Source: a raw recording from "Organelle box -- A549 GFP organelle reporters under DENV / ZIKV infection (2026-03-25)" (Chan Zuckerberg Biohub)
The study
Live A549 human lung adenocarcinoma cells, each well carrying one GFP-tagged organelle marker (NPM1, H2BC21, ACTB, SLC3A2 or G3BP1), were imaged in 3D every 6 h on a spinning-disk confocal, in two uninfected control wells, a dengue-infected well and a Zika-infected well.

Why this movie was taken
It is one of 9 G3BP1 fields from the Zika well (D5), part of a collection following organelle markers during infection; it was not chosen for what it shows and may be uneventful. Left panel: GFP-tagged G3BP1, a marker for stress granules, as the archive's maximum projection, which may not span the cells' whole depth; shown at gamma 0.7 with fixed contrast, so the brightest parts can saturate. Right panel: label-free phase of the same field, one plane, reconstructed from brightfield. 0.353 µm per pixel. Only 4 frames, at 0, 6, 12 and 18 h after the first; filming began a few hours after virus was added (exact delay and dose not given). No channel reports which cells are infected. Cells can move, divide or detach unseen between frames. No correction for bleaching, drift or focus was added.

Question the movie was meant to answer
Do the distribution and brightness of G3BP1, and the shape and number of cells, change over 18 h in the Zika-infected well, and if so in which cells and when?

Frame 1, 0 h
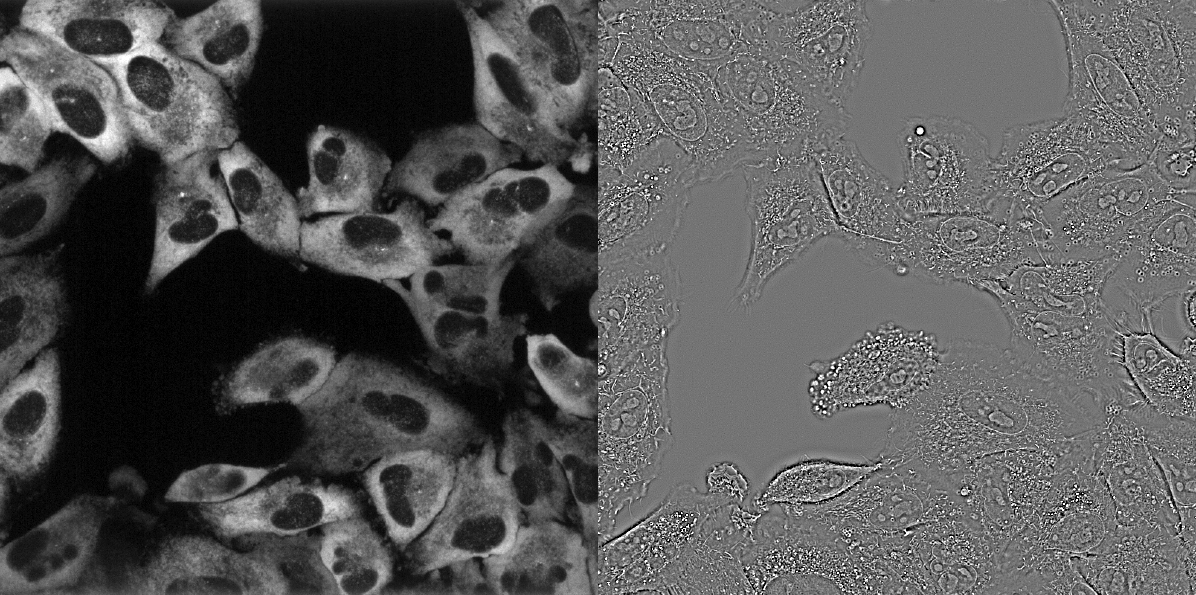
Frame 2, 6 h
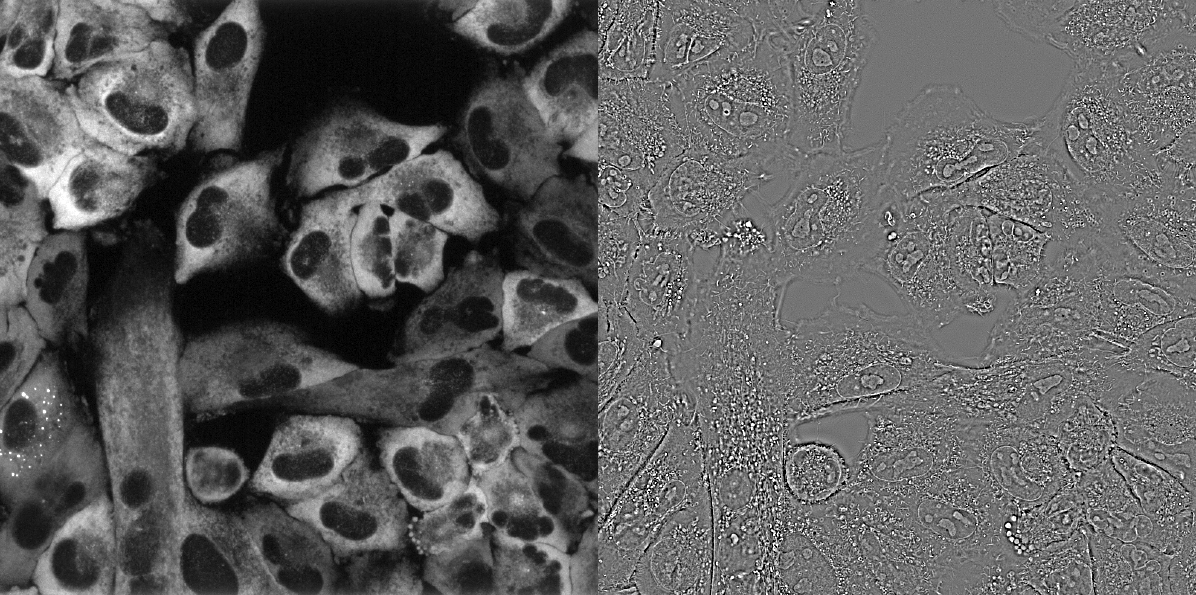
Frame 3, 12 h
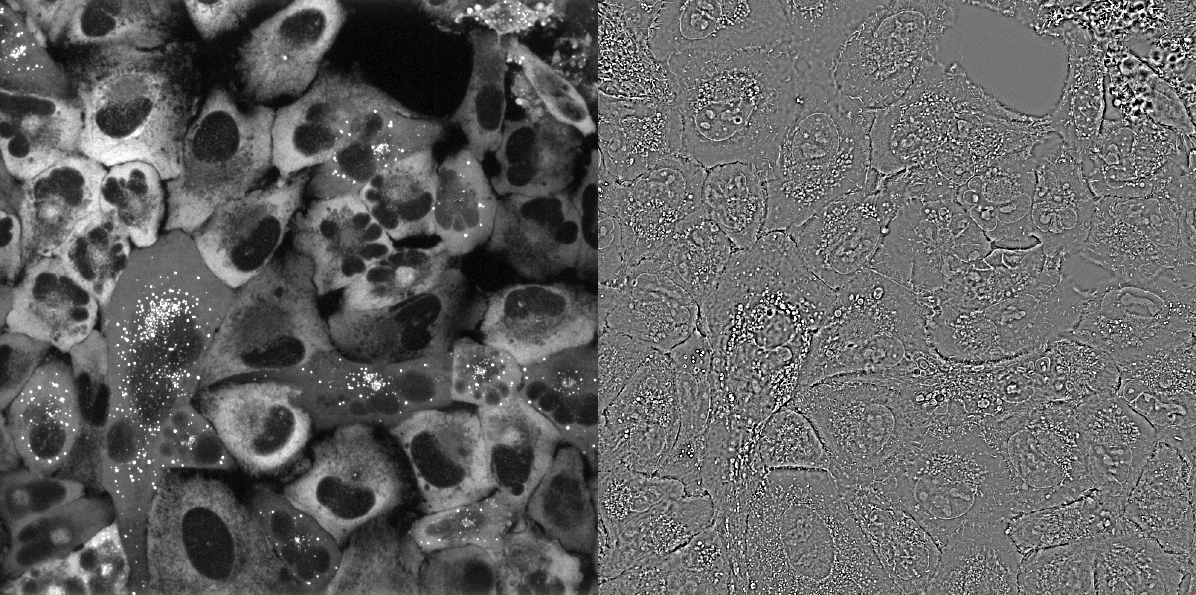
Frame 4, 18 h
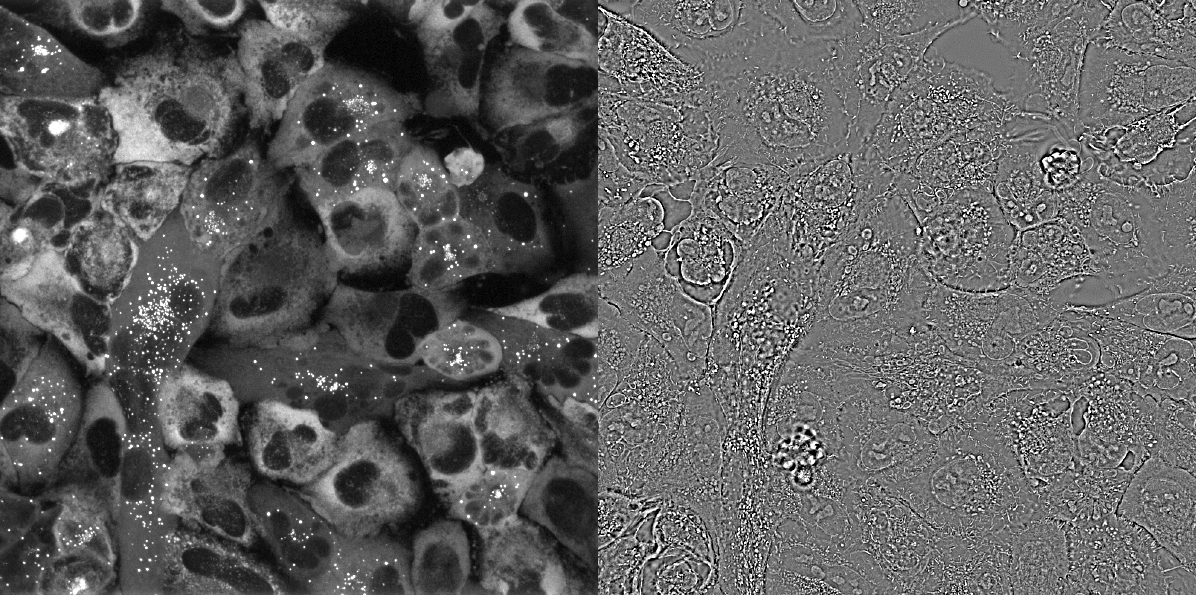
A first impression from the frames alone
Soft juxtanuclear G3BP1 patches may mature into single large masses, a second kind of G3BP1 assembly distinct from the small foci. Seen: at 12 h several lobed-nucleus cells hold a soft, rounded G3BP1 patch between the nuclear lobes and few or no small foci. At 18 h two cells in this group hold one compact, irregular, very bright mass in the same kind of place, and the cytoplasm around it is mottled. Known: Zika reorganises the juxtanuclear ER and centrosomal region, and aggresomes form at the microtubule-organizing centre. Inference: G3BP1 may follow a slow, single-site route in these cells instead of the scattered-granule route. The candidates are recruitment to a replication compartment, an aggresome, or fused condensates. The 12 h and 18 h cells are matched by neighbourhood only, so maturation is not directly shown.

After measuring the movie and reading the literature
Single bright G3BP1 masses beside nuclei after infection
In one Zika-infected well and one dengue-infected well, nine lung cells that we measured late in the film held the stress-granule protein G3BP1 in one large bright clump, in seven of them beside the nucleus; we recognised none in two uninfected fields, but what the clumps are, and whether softer patches turn into them, is untested.

What could not be tested comes first. Nothing here marks infection, the centrosome, ER or ubiquitin, frames are 6 h apart, and cells were not scored blind. Cause and composition are therefore inference.

The first reader's picture holds. At 12 h lobed-nucleus cells in the Zika field carry soft, round G3BP1 patches in the nuclear notch, inside a darker zone (6 measured). At 18 h two cells in the named group hold a mass 5-6 µm across that saturates the display, over 2.2 times the brightest decile nearby. Phase shows granular cytoplasm there, not a refractile body. The lower-left mass is at the frame edge, in a corner where masses already existed at 12 h in an overbright cell.

The masses are not specific to Zika. I measured 9, chosen by eye: 5 in three Zika fields and 4 in one dengue field. By eye 7 of 9 lie beside the nucleus; one overlies it and one is in a rounded cell. I recognised none in two control fields, though one holds a borderline speckled cluster at a cell edge, and detectors alone gave control hits on bright cytoplasm. This is one well per virus: consistency, not replication.

Much of the interpretation is weaker. Soft patches are 0.8-1.9 times the brightest decile nearby (8 of 8), so they may be cytosol in an organelle-poor centre. Maturation has one persuasive pair and one weak pair; the other 4 of 6 patches at 12 h are not shown to become masses, and some sit where cells with scattered foci are found later. In the dengue field a cell recognisable by three nuclear lobes had no patch at 12 h and a mass at 18 h. Nor are the two kinds cleanly distinct: 5 of 9 masses have few or no foci, the rest have some, many, or look granular.

Projection, reduction and clipping could merge overlapping foci into one apparent mass, place it over or beside the nucleus, and hide its inner texture. They would not by themselves create so much extra signal, as they apply equally to controls.

The setting is known. The nearest paper I opened shows Zika gathering replication vesicles and aggresome components at the microtubule-organising centre of A549 cells; others show a compartment beside a bean-shaped nucleus and G3BP1 with Zika dsRNA. I infer G3BP1 recruitment to this domain at about 50%, with merged granules (about 35%) the main rival. What is left as new is only the live G3BP1 view. The record has no paper.

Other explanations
(1) Soft patches are only cytosol in an organelle-poor centre: cores are 0.81-1.93 times the brightest decile nearby in 8 of 8 measured. About 60% for the patches, under 5% for the masses. (2) Masses are clustered or fused small granules (stress granules or RNase L bodies) rather than a second kind. For: 1 of 9 has a swarm of foci with it, 1 of 9 is granular, 2 of 9 have some foci; many Zika-well cells have juxtanuclear swarms; projection and clipping can merge foci. Against: 5 of 9 have few or no foci by eye. About 35%. (3) Stress or dying-cell aggregate, not specific to virus. For: mottled cytoplasm around ZIKV_1 (55,126), overbright lower-left cell, rounded cells at ZIKV_3 (114,521) and ZIKV_7 (33,11). Against: the 4 DENV_2 cells have smooth cytoplasm; none recognised in controls. About 25%, overlapping with the best explanation. (4) Debris or autofluorescence: one control cluster looks like this; the measured ZIKV_1 masses have nothing refractile in phase. About 5%. (5) GFP-G3BP1 reporter artefact: controls have small juxtanuclear specks but no mass recognised. About 5% as full cause. Percentages overlap.

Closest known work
Nearest opened: PMC13288479 (passages), WNV and ZIKV induce aggresome formation at the MTOC in A549, with replication vesicles, ubiquitin, HDAC6 and a vimentin cage. Same: cell line, Zika, one juxtanuclear site. Differs: fixed cells; G3BP1 is used there as a stress-granule marker in WNV (about 30% of cells), and no G3BP1 mass is described in passages read. PMC6613768 (opened in passages): G3BP1 strongly colocalises with ZIKV dsRNA and with E and is found with replication complexes; fixed cells, no single compact mass or time course in passages read. PMC8699624 (opened in passages): compact toroidal juxtanuclear viroplasm, bean-shaped nucleus, microtubules at its core, 23% of cells at 12 h to 79% at 24 h; DENV similar but slower; no G3BP1 in passages read. PMC10830107 (opened in passages): stress granules in about 10% of ZIKV-infected A549; RNase L bodies after dsRNA in wild-type A549. PMC13336449 (opened in passages): G3BP1 in about 1 µm viral-RNA condensates, smaller than these masses. PMC10754076 (not opened, abstract): live convergence of ER clusters into a perinuclear main replication compartment; G3BP1 not in the abstract. PMC7008361 (not opened): RNase L bodies distinct from stress granules. Left as new: only the live G3BP1 view, with a mass appearing between frames 6 h apart.

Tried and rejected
The detectors in checks also pick up bright cytoplasm, at 0 h and in controls, so raw counts are not evidence: a check gave 1 hit in uninfected2_8 and 2 in uninfected1_6, and a check several in each, including the speckled cluster. A check control hits were partly judged on a montage; a check control hits only on whole-field views. Control soft patches were not measured with the a check test, so absence of soft patches in controls is not claimed. A check printed nothing and was rerun. Fate of (410,276) is ambiguous: cells nearby at 18 h carry swarms of foci; the two dim lower-left patch cells are likewise in a spot held at 18 h by cells with foci. The DENV_2 (253,213) pair is less certain than the three-lobed cell; its 12 h candidates show no mass. Folders other3 and other10 were on disk, but I had not opened them through the tool and did not use their images. Signal excess is not a conserved-mass measure, given saturation and projection.

